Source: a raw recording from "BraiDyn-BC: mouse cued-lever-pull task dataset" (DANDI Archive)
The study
25 mice were imaged across the dorsal cortex over 15 sessions of learning to pull a lever after a tone for water, and also at rest and under anaesthesia with sensory stimuli. The collection asks how cortex-wide activity relates to movement and to behavioural change in learning.

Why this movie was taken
It is an awake resting recording made before the first training day: no tones or rewards, lever free to pull. Head-fixed male VG1-GC#116 (VGluT1-Cre::Ai162, 101 days old) expresses GCaMP6s in excitatory neurons, imaged through the intact skull; signals are population activity, not single cells. Left panel: blue-excited fluorescence, fixed contrast. Right panel: blue minus violet dF/F (reduces blood-flow signals; some remain on vessels), against each pixel's 25th percentile in this clip, -5.6% (black) to +34.3% (white). Olfactory bulbs top, visual cortex bottom, left hemisphere left. The 0-59.4 s excerpt of a longer recording has 199 frames, each averaging 9 raw frames (about 0.3 s), so faster events are blurred. No spatial scale. Lever pulls: 0.3, 0.9, 20.0-20.2, 58.8-59.3 s; lick contacts: 0.3-1.0, 20.0-20.2, 58.9-59.3 s. Load-sensor movement was above session average at 0-4 and 40-44 s. The clip was not chosen for content and may be uneventful.

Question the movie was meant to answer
How does activity vary across the dorsal cortex and over time at rest, and does it relate to spontaneous movement?

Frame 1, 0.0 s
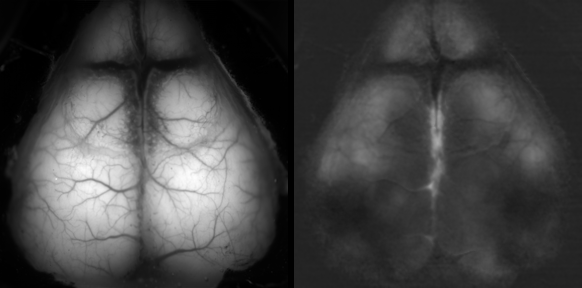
Excitatory neurons across both hemispheres of the mouse dorsal cortex report their activity here through GCaMP6s, which brightens when spiking and synaptic drive raise calcium inside them. Each point pools the cell bodies and neuropil of many neurons beneath the intact skull, crossed by light-absorbing surface vessels. From front to back lie the olfactory bulbs, frontal motor areas, somatosensory cortex and, posteriorly, retrosplenial and visual cortex. Callosal and thalamic connections normally coordinate the two sides, while arousal and movement can recruit wide territories. With no tone or reward, the recording asks how this activity organises itself and whether it follows spontaneous movement.

The cortex is already unevenly active. Frontal and anterolateral cortex are raised on both sides, with a focus in lateral cortex that is probably orofacial or forelimb sensorimotor, whereas posterolateral cortex sits lower and medial parietal cortex stays near baseline. The olfactory bulbs are modestly raised. This near-symmetrical pattern fits an animal in motion: load-sensor movement is high, and a pull and licking begin at about 0.3 s. Without earlier frames, preparation, ongoing movement and arousal cannot be separated. The bright midline strip and its branches follow the sagittal sinus and its veins, so they probably reflect residual blood signal rather than the most active neurons.

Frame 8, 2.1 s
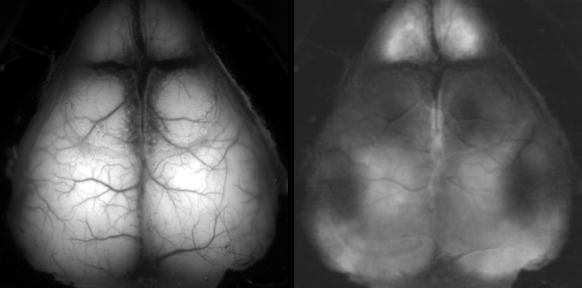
Cortical activity shifts backward in stages, near-symmetrically in both hemispheres, rather than rising everywhere at once. As the mouse pulls and licks, medial somatosensory and parietal cortex strengthens steadily from the first frames, tripling from about 3% to 9% by 0.6 s and reaching 13% by 1.2 s; this territory probably includes limb and trunk areas, so sensory feedback from moving limbs and posture is a plausible drive. The climb has begun by the first recorded pull, and load-sensor movement is already high, so the pull alone need not cause it. Frontal and anterolateral cortex fades more slowly, mostly after 1.2 s, and GCaMP6s's decay means its spiking probably fell earlier than the signal did.

After the last lick contact, posterior cortex, including visual areas, rises sharply between 1.5 and 1.8 s and keeps building, while the olfactory bulbs, already climbing, nearly double. With load-sensor movement still high, this may reflect continuing body movement and arousal, with sniffing perhaps engaging the bulbs; neither arousal nor breathing is measured here. Lateral cortex, probably including whisker somatosensory areas, stays low, so the recruitment is selective. The midline signal drops abruptly at 1.5 s and partly returns, out of step with neighbouring cortex, supporting a vascular or motion origin.

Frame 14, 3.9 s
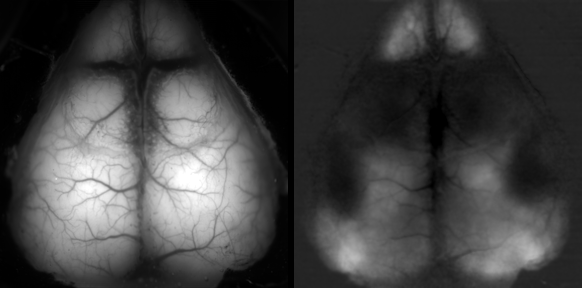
Activity keeps separating into a quiet anterior cortex and an active posterior cortex. Excitatory neurons in visual cortex, primary and posterolateral, strengthen in both hemispheres until about 3.3 to 3.6 s and remain the most active at 3.9 s. Medial somatosensory cortex peaks near 2.7 s, holds at a slightly lower level to 3.6 s and then falls, although a compact focus survives at 3.9 s, clearer on the right. Frontal motor and lateral cortex fall to near or below baseline. Load-sensor movement stays high without pulls or licks, so movement does not simply raise the whole cortex. Arousal or changing visual input could sustain the posterior response, but neither is measured.

The olfactory bulbs peak at about 2.4 to 2.7 s and then decline over about a second, as expected if mitral and tufted cell drive has waned and GCaMP6s is decaying.

The midline turns from bright to dark between 2.7 and 3.0 s, too abruptly for calcium decay, so blood or brain movement probably exaggerates the simultaneous frontal drop.

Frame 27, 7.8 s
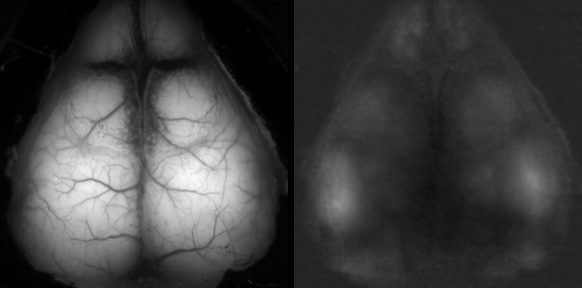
The cortex reverses its earlier pattern: lateral cortex, previously its quietest large territory, becomes its most active, while medial and visual areas go quiet. As movement drops out of its high period at about 4 s, excitatory drive to medial somatosensory cortex and the olfactory bulbs fades, largely by 6 s. The posterolateral visual focus outlasts them, then disappears between 6.6 and 7.8 s, too slowly for GCaMP6s decay alone, so some firing probably continued there.

Lateral cortex, probably whisker barrel cortex, recovers from its posterior side forward and forms a distinct focus in both hemispheres by 6.6 s, slightly stronger on the left, sharpening by 7.8 s. Frontal-anterolateral cortex rises more weakly, peaks near 7.2 s and dims. This pairing could reflect whisking or coupled spontaneous whisker sensory-motor activity; whiskers are not measured. With no pull or lick, strong regional activity clearly does not require either. The frontal recovery to 5.1 s accompanies midline brightening, so part may be vascular.

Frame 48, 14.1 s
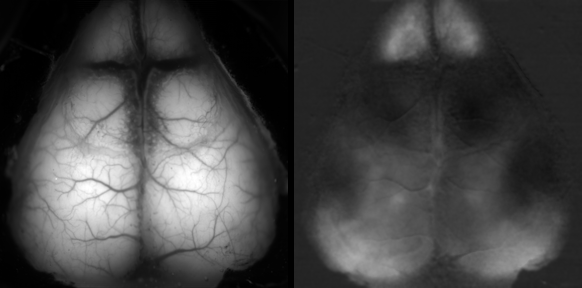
The cortex passes through a quiet spell and then returns to the posterior-plus-bulb pattern seen near 2 s. Lateral, probably whisker, cortex weakens by 9.0 s. By 9.9 s, paired medial foci appear in both hemispheres, probably in limb/trunk somatosensory or parietal cortex, while frontal cortex falls and the olfactory bulbs brighten modestly. The cortical foci fade by 10.8 s, leaving most cortex weak until 13.2 s.

Visual cortex then rises on the left first, reaching 9% at 13.5 s against 2% on the right, which catches up by about 14.1 s. The bulbs follow from 13.8 s and medial parietal cortex rises less, while frontal and lateral cortex stay low. No pull or lick accompanies this, but load-sensor movement over 12 to 14 s, although just below the session average, is the highest since the first movement period. A small movement could therefore drive the pattern, as could an unmeasured arousal change with sniffing.

The sagittal sinus and its veins, faint from 12.0 s, flare abruptly at 13.2 s as the left visual rise begins and fade by 14.4 s. A blood-volume or pressure change, or a small brain movement, probably accompanies the event, so some of the diffuse medial rise may be residual blood signal.

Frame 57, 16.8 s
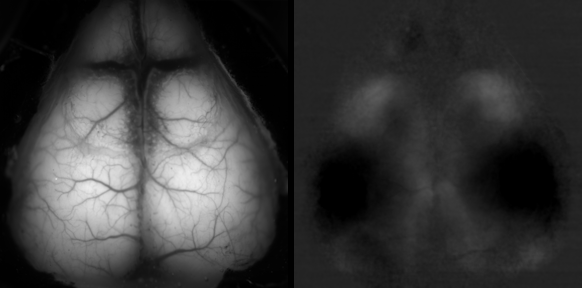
The cortex swaps its posterior-plus-bulb pattern for an anterior one, through two posterior bursts. The first peaks near 14.4 s. The olfactory bulbs and medial parietal cortex then lose drive, reaching about baseline by 15.6 s, while visual cortex holds on. Visual cortex brightens again at 15.9 s without the bulbs, which dip below baseline, so the two can be recruited separately. A weaker rise across medial and frontal cortex accompanies this second burst and could be partly vascular.

By 16.2 s visual cortex has lost about half its signal while anterior frontal cortex and a retrosplenial strip beside the midline strengthen. By 16.8 s paired frontal-anterolateral foci, probably motor or orofacial, dominate while visual cortex has quieted.

Lateral, probably barrel, cortex falls to its lowest level so far on both sides, reaching the bottom of the display range. The trough is equally deep before blood correction, so withdrawn thalamic drive or local inhibition is more likely than a correction error. This opposition weakens my earlier suggestion of whisker sensory-motor coupling at 7 s. No pull or lick accompanies the switch.

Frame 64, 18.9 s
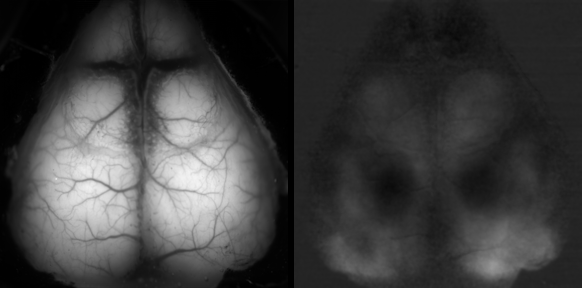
Activity passes from frontal cortex along the midline into visual cortex. Frontal-anterolateral foci weaken from 17.1 s as paired retrosplenial foci strengthen, and by 17.4 s these form wedges continuous with a medial frontal band. Visual cortex follows strongly by 18.0 s and stays active to 18.9 s after the retrosplenial signal fades. In other mice, retrosplenial cortex exchanges connections with visual and cingulate/secondary motor cortex, so this may be spread through that network, though a shared thalamic or arousal drive is possible. The retrosplenial wedges flank a darker sinus, favouring neural activity over sinus blood signal.

The visual response is broader and stronger on the right, so the hemispheres need not be recruited equally. The olfactory bulbs stay below baseline, again separating them from visual recruitment.

Lateral, probably barrel, cortex recovers from its trough, while the lowest activity moves medially, probably into limb/trunk somatosensory or parietal cortex. Because the next pull comes at 20.0 s, preparation cannot be excluded or inferred from this sequence alone.

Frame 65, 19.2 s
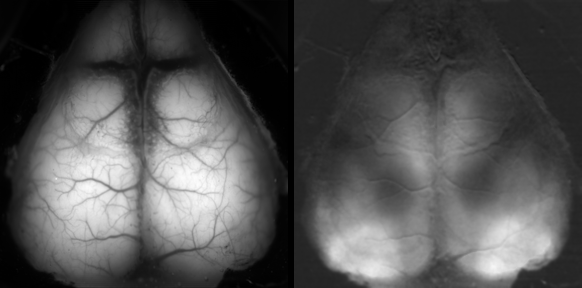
The cortex enters an abrupt, widespread activation within about 0.3 s, strongest at the back. Visual cortex rises to about 25% on both sides, from 4% on the left and 10% on the right, so the asymmetry present since 18.0 s now looks more like a lead of about a second than lasting one-sided recruitment. Medial cortex beside the midline rises to 16 to 18%, slightly more on the left, probably in medial motor or hindlimb cortex. The near-simultaneous rise favours a shared thalamic or arousal drive over slow spread between areas.

Recruitment is still selective: limb/trunk somatosensory or parietal cortex remains a relative trough, though shallower, and anterolateral frontal cortex and the olfactory bulbs stay low.

Vessel outlines sharpen suddenly, as a slight brain shift would produce, so the mouse may have begun to move. The rise is nearly as large before blood correction, however, and the shift is far too small to create it, so most of it is probably calcium. The pull follows about 0.8 s later, so early movement, arousal or preparation could contribute, but this frame cannot separate them.

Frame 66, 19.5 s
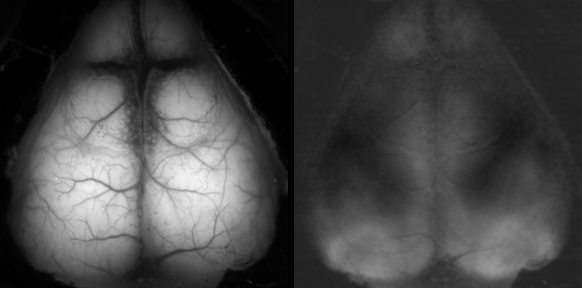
Visual and medial cortex lose about half their raised signal within about 0.3 s, while the olfactory bulbs brighten to 4 to 5%, slightly more on the left. The fall is equally fast before blood correction. In other transgenic mice GCaMP6s takes about 0.4 to 0.5 s on average to halve, with wide spread (PMC4177405), so firing probably stopped abruptly rather than tailing off. The event at 19.2 s therefore looks like a brief synchronous burst, still compatible with a shared thalamic or arousal drive.

The regional pattern survives the fall. Visual cortex remains the most active territory on both sides, at about 12 to 13%, and medial cortex keeps a band of 8 to 9% beside the midline. Limb/trunk somatosensory and anterolateral cortex return to near baseline, perhaps because their drive is weaker.

The bulbs rise against the general fall, which suggests renewed olfactory drive, perhaps from sniffing. The pull is still about 0.5 s away, so preparatory movement or arousal is possible, but no motor-cortex focus on either side marks it yet.

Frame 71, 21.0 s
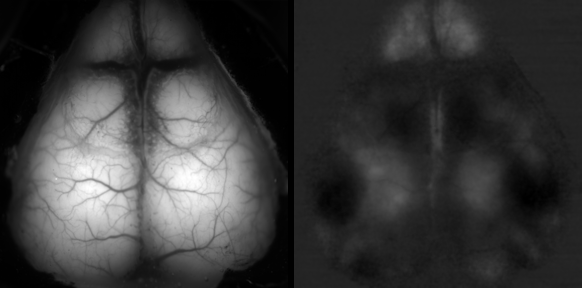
The cortex runs through an anterior-to-medial sequence around the pull and lick at 20.0 to 20.2 s, much as it did around the first ones. Visual cortex falls sharply by 19.8 s as frontal cortex begins a faint rise. Frontal-anterolateral cortex, probably orofacial and forelimb sensorimotor areas, strengthens on both sides by 20.1 s, peaks near 20.4 s and fades. Paired medial foci, probably limb/trunk somatosensory cortex, then build from 20.4 to 21.0 s, more extensive on the left, while the olfactory bulbs hold the modest rise they began at 19.5 s.

The repeated order makes a link with pulling and licking more credible. The anterolateral response probably mixes motor output with orofacial and forelimb feedback, while the medial foci, rising after the pull ends, fit later sensory feedback or postural adjustment. Lateral, probably barrel, cortex stays suppressed, so recruitment remains selective.

The sinus and its branches flare at 19.8 to 20.1 s, probably from movement or blood; this makes the faint frontal onset before the pull weak evidence for preparation.

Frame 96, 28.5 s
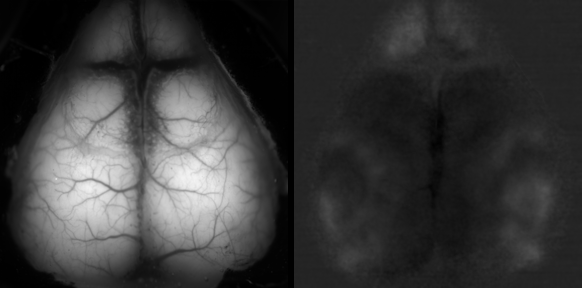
Lateral cortex, probably barrel cortex, swings from deep suppression to being the most active territory, then gives way. The bulbs and the right medial focus that followed the pull have largely faded by 22.2 s, while the left one persists at about 6% and merges into a weak, diffuse cortical rise. Lateral cortex emerges from it, more clearly on the right from 24.3 s, and forms strong foci by 26.1 s, still larger on the right; the left matches it only at 27.0 s.

Paired medial frontal foci, stronger on the right, accompany that peak while limb/trunk cortex between them is low. In other mice, barrel and whisker motor cortex are reciprocally connected, so this revives the whisker sensory-motor coupling I had discounted at 16.8 s; whisking remains a guess. No pull, lick or high load-sensor movement accompanies it.

The bulbs rise from 26.4 s to about 10% at 27.0 to 27.3 s as frontal cortex drops, now without strong visual recruitment, so the two dissociate in both directions. By 28.5 s lateral activity is weaker, surviving mainly along the posterolateral rim on the left. The darkened midline suggests a blood change may deepen the frontal-medial low.

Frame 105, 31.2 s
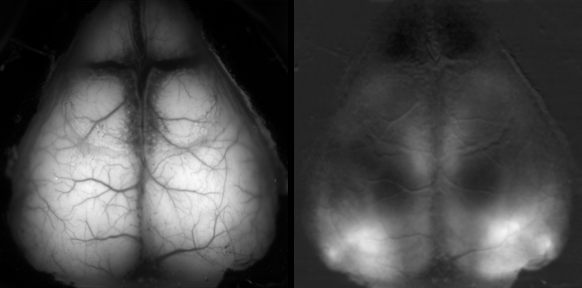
The cortex leaves its weak lateral state and runs two visual-medial bursts about 1.5 s apart. Lateral activity lingers at 28.8 s. Excitatory neurons in visual cortex, with paired strips beside the midline that are probably medial motor and retrosplenial cortex, rise from 29.1 s and peak at 29.7 s near 20% on both sides. Limb/trunk-parietal cortex stays low, and the olfactory bulbs drop below baseline at 29.1 to 29.4 s. By 30.0 s visual cortex has fallen to 6 to 7%, and it is nearly quiet by 30.3 s, while the deepest low moves laterally into probable barrel cortex. At 31.2 s the pattern returns, with visual cortex reaching about 25%.

Vessel outlines sharpen with both bursts, so a slight brain shift probably accompanies them, but both bursts are almost as large before blood correction and keep a sharp regional shape, which favours real firing. The bulb low is about half as deep before correction, so blood signal may exaggerate it. The recurring visual-medial pattern resembles 19.2 s, but no pull or lick follows for over 27 s, so pull preparation is now a weaker explanation for that event. Shared thalamic or arousal drive, perhaps with a small unmeasured movement, remains plausible.

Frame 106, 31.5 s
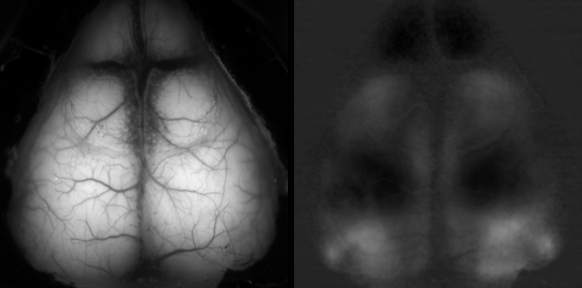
The second visual-medial burst loses more than half its signal within about 0.3 s, leaving a selective pattern. Excitatory neurons in visual cortex fall from about 25% to 11% but remain the most active on both sides, keeping the same paired foci, probably primary and lateral visual areas. The fall is as fast before blood correction and lies within the broad spread of GCaMP6s decay in other transgenic mice (PMC4177405), so a brief synchronous burst of firing that stopped abruptly is more likely than an artifact. The medial strips shrink to faint bands.

Frontal-anterolateral cortex, probably motor or orofacial, edges up in both hemispheres against this general fall, suggesting new local drive. No pull or lick accompanies it. Limb/trunk-parietal cortex sinks below baseline, and the trough spreads laterally toward barrel cortex, perhaps through reduced thalamic drive or local inhibition.

The olfactory bulbs stay low, about half as deeply before blood correction, so their low is probably partly real and partly residual blood signal.

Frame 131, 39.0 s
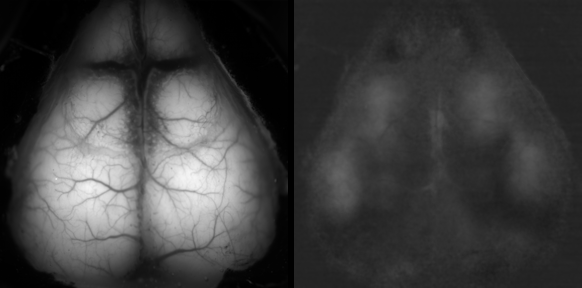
The cortex alternates between a frontal state with barrel suppression and brief visual bursts, then settles into a paired lateral-frontal state. By 32.1 s frontal-anterolateral cortex, probably motor or orofacial, is raised while visual cortex is quiet and probable barrel cortex sinks to the bottom of the display. Visual cortex bursts on both sides at 32.4 to 32.7 s and quiets by 33.3 s; the frontal band returns more strongly by 33.9 s with barrel cortex low again. At 34.5 s visual cortex bursts to 15 to 18% with medial cortex, while the frontal band stays raised. Both troughs resemble 16.8 s, supporting recurring opposition, through inhibition or withdrawn thalamic drive. The 32.1 s trough is as deep before blood correction, but the 33.9 s one is much shallower, so blood signal exaggerates it.

After a nearly flat state at 35.4 s, visual and retrosplenial cortex recover, mostly on the right, while a lateral focus appears first on the left. Compact barrel foci are clear bilaterally by 37.5 s; by 39.0 s paired frontal foci are about as strong.

These frontal foci lie close to the centres of the earlier band, so overlapping frontal populations may accompany both barrel suppression and barrel activity. Whisker sensory-motor coupling remains plausible; no pull or lick occurs.

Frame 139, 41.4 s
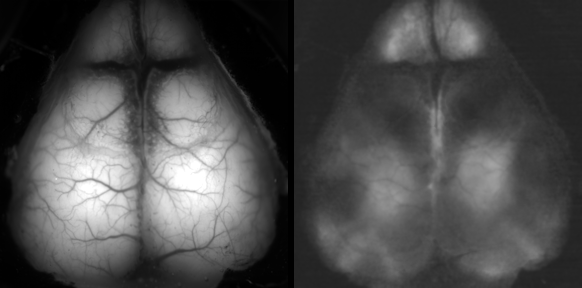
The cortex leaves its lateral-frontal state for a movement-associated one led by medial somatosensory cortex. Barrel and frontal foci nearly vanish by 39.3 s. By 39.6 to 39.9 s excitatory neurons in probable limb/trunk cortex are active on both sides, left more strongly, while frontal cortex sinks below baseline and the olfactory bulbs begin to rise. Frontal-anterolateral cortex then reverses, pulsing to 7 to 8% on both sides at 40.8 s before fading, as it did around the earlier pulls and licks. Because no pull or lick is recorded here, that response can accompany movement without lever or spout contact. By 41.1 s the right medial focus has slightly overtaken the left, the bulbs are strongly active and posterolateral visual areas have joined; all persist at 41.4 s.

Load-sensor movement becomes high at about 40 s, and the pattern resembles that near 2 s. This strengthens the body-movement link and suggests that medial recruitment reflects limb or postural feedback rather than pulling itself. Sniffing and arousal may drive the bulbs and visual cortex.

The sinus flares at 40.2 to 40.8 s, after the medial foci appear, so it cannot explain their onset, though movement or blood may inflate the later diffuse rise.

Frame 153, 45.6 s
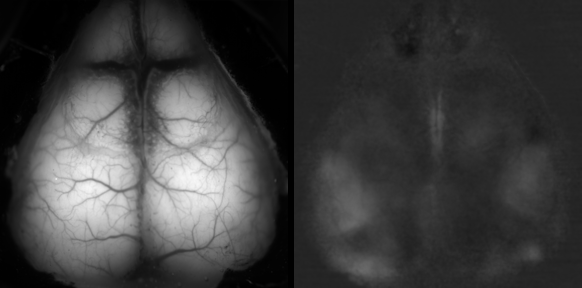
The movement-associated state peaks and then collapses as the high-movement period ends at about 44 s, with no pull or lick. Excitatory neurons in probable limb/trunk cortex stay strongly active on both sides through 42.9 s, while activity fills visual cortex behind them. Frontal and barrel cortex remain low, deepest near 43.5 s, so movement again recruits selected areas. Before blood correction the medial peak is a little over half as large but has the same place and timing, so the firing is probably real while its size is inflated, probably by the blood-volume increase that accompanies activity.

Medial cortex fades first, from 43.2 s; posterolateral visual cortex and the olfactory bulbs persist to 44.1 s. By 45.0 s the cortex is nearly flat and the bulbs are near baseline, lowest on the left, suggesting that olfactory drive, perhaps from sniffing, has stopped.

By 45.6 s barrel foci emerge bilaterally, larger on the left, beside a residual posterolateral visual focus. This repeats the sequence after the first movement period, so barrel recovery may be a post-movement state, perhaps through released inhibition or whisking.

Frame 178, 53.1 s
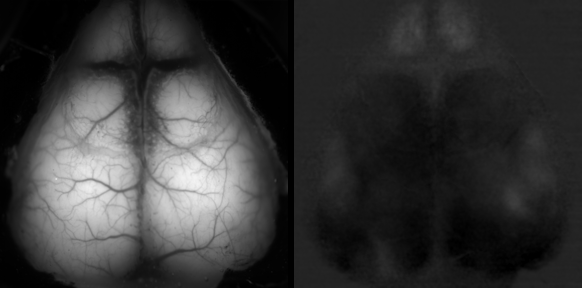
The cortex first recruits lateral and visual areas together, then returns to lateral activity with visual cortex quiet. By 46.8 s excitatory neurons in probable barrel cortex and visual cortex are active on both sides, visual cortex about twice as strongly on the right. The burst is just as large before blood correction, which favours real firing. This co-activation shows that barrel and visual cortex need not alternate. By 48.0 s the burst has collapsed to baseline, and a lateral low, deeper on the right, follows at 48.3 to 48.6 s. Near 48.0 s fluorescence falls across most cortex before correction, so a blood-volume rise probably accompanies the collapse.

At 49.2 s barrel foci coexist with a broad frontal-anterolateral rise, another sign that frontal activity does not require barrel suppression. Barrel activity weakens, then peaks bilaterally at 51.3 s, while posterolateral visual cortex lies at or below baseline, perhaps through inhibition or reduced thalamic drive.

By 52.5 s the olfactory bulbs brighten slightly as frontal cortex sinks, and by 53.1 s the barrel foci have faded and most cortex is dark. This resembles 27.3 s, with a smaller bulb response; sniffing could drive the bulbs. No pull, lick or high load-sensor movement accompanies these switches.

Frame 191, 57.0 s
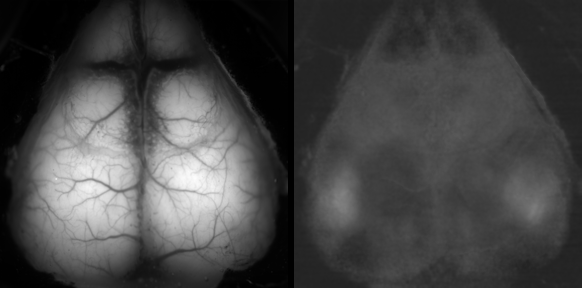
Lateral cortex, probably barrel cortex, becomes the dominant territory again, in pulses that the two hemispheres share unevenly. Excitatory neurons there recover on both sides by 53.7 s, so the fading at 53.1 s was only a brief dip, and the olfactory bulbs fall to about baseline. At 54.3 s a narrow strip of left visual cortex activates without a right counterpart. By 55.2 s the left barrel focus has nearly vanished while the right persists, so callosal coupling does not enforce equal activity. The left then recovers, and both foci are strong by 57.0 s.

Visual cortex stays mostly suppressed until 56.1 s. A broad rise then spreads over frontal and, more weakly, visual and limb/trunk-parietal cortex, but before blood correction it is only 1 to 3%, so much of it is probably vascular; the barrel foci stand out at 5 to 6% even so. Whisking could drive the barrel foci, but their recurrence more than 10 s after high movement ended weakens my post-movement explanation. The next pull is 1.8 s away, too far to infer preparation.

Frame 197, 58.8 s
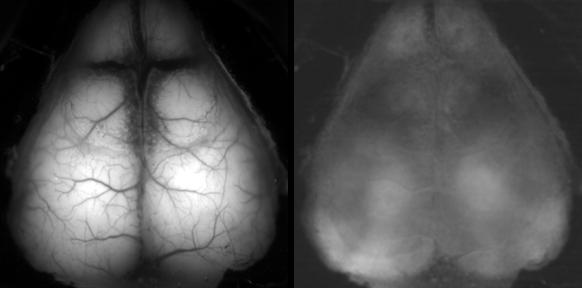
The cortex drops out of its barrel-dominated state, passes through a brief widespread lull, and enters a medial-posterior state as the mouse starts to pull. Probable barrel foci hold on both sides until 57.3 s, then weaken. By 58.2 s they are less than half as strong and the rest of the cortex has returned to near baseline, so the broad rise at 57 s has ended.

At 58.5 s excitatory neurons in probable limb/trunk cortex form paired foci. By 58.8 s these are strong, visual cortex has risen sharply, most strongly on the left, and the olfactory bulbs have switched from low to active. Anterolateral frontal cortex stays low. The foci and the visual rise are clear before blood correction, but the weak rise elsewhere is mostly absent there, so blood signal probably broadens the pattern.

The medial foci begin in the 0.3 s before the recorded pull and licks, without a frontal lead. This corrects my 21.0 s reading: feedback from the pull cannot be their only cause, and the anterior-to-medial order is not fixed. Postural movement, preparation or arousal could start them.

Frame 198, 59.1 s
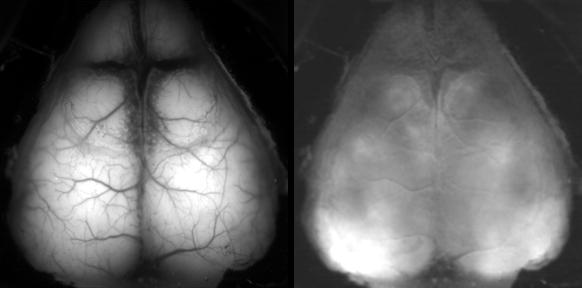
The cortex shifts from its medial-posterior state to a broader sensorimotor and visual one while the mouse pulls and licks. Excitatory neurons in visual cortex are now the most active, strongest on the left, and new paired foci appear in frontal cortex and in more lateral sensorimotor cortex, probably forelimb or orofacial areas. These could mix motor output with feedback from the paw and mouth. The medial limb/trunk foci lose their outline within about 0.3 s as the surrounding cortex rises. Probable barrel cortex keeps a small relative trough on each side, so recruitment is still uneven.

Frontal foci here follow medial ones, the reverse of the order around the 20 s pull. Blood correction adds about 4 to 7 points to the frontal and medial rise, so its breadth is probably partly vascular, whereas the visual rise is already 23 to 28% before correction and the compact paired foci favour real firing.

The olfactory bulbs dim by about a quarter, no faster than GCaMP6s can decay, so their brief activation at 58.8 s may have been real and already ended.

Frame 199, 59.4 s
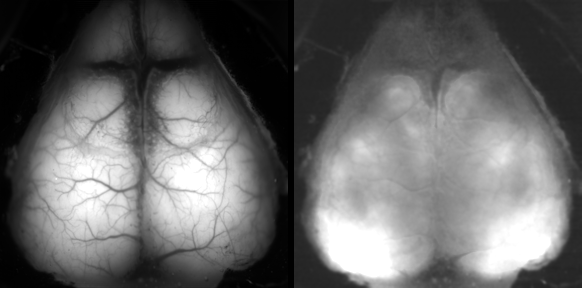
Visual cortex strengthens on both sides as the pull and licking end at about 59.3 s. The right side largely catches up with the left, so the earlier asymmetry was mostly a brief lead, as at 19.2 s. Both sides now reach the display limit, but before blood correction, where nothing saturates, they differ by only about 2 points near 31%. The paired frontal and lateral sensorimotor foci persist and brighten, as expected if movement output or paw and mouth feedback continues, or if GCaMP6s is still integrating recent spikes.

The visual peak is the strongest in the excerpt both before and after correction, which favours real firing, although correction still enlarges the broad frontal and medial rise. Barrel cortex rises too, keeping only a small, shallower trough, and retrosplenial cortex beside the midline lags, while the olfactory bulbs dim further. Even near its strongest, recruitment is therefore regional. Arousal or changed visual input could drive visual cortex; neither is measured.

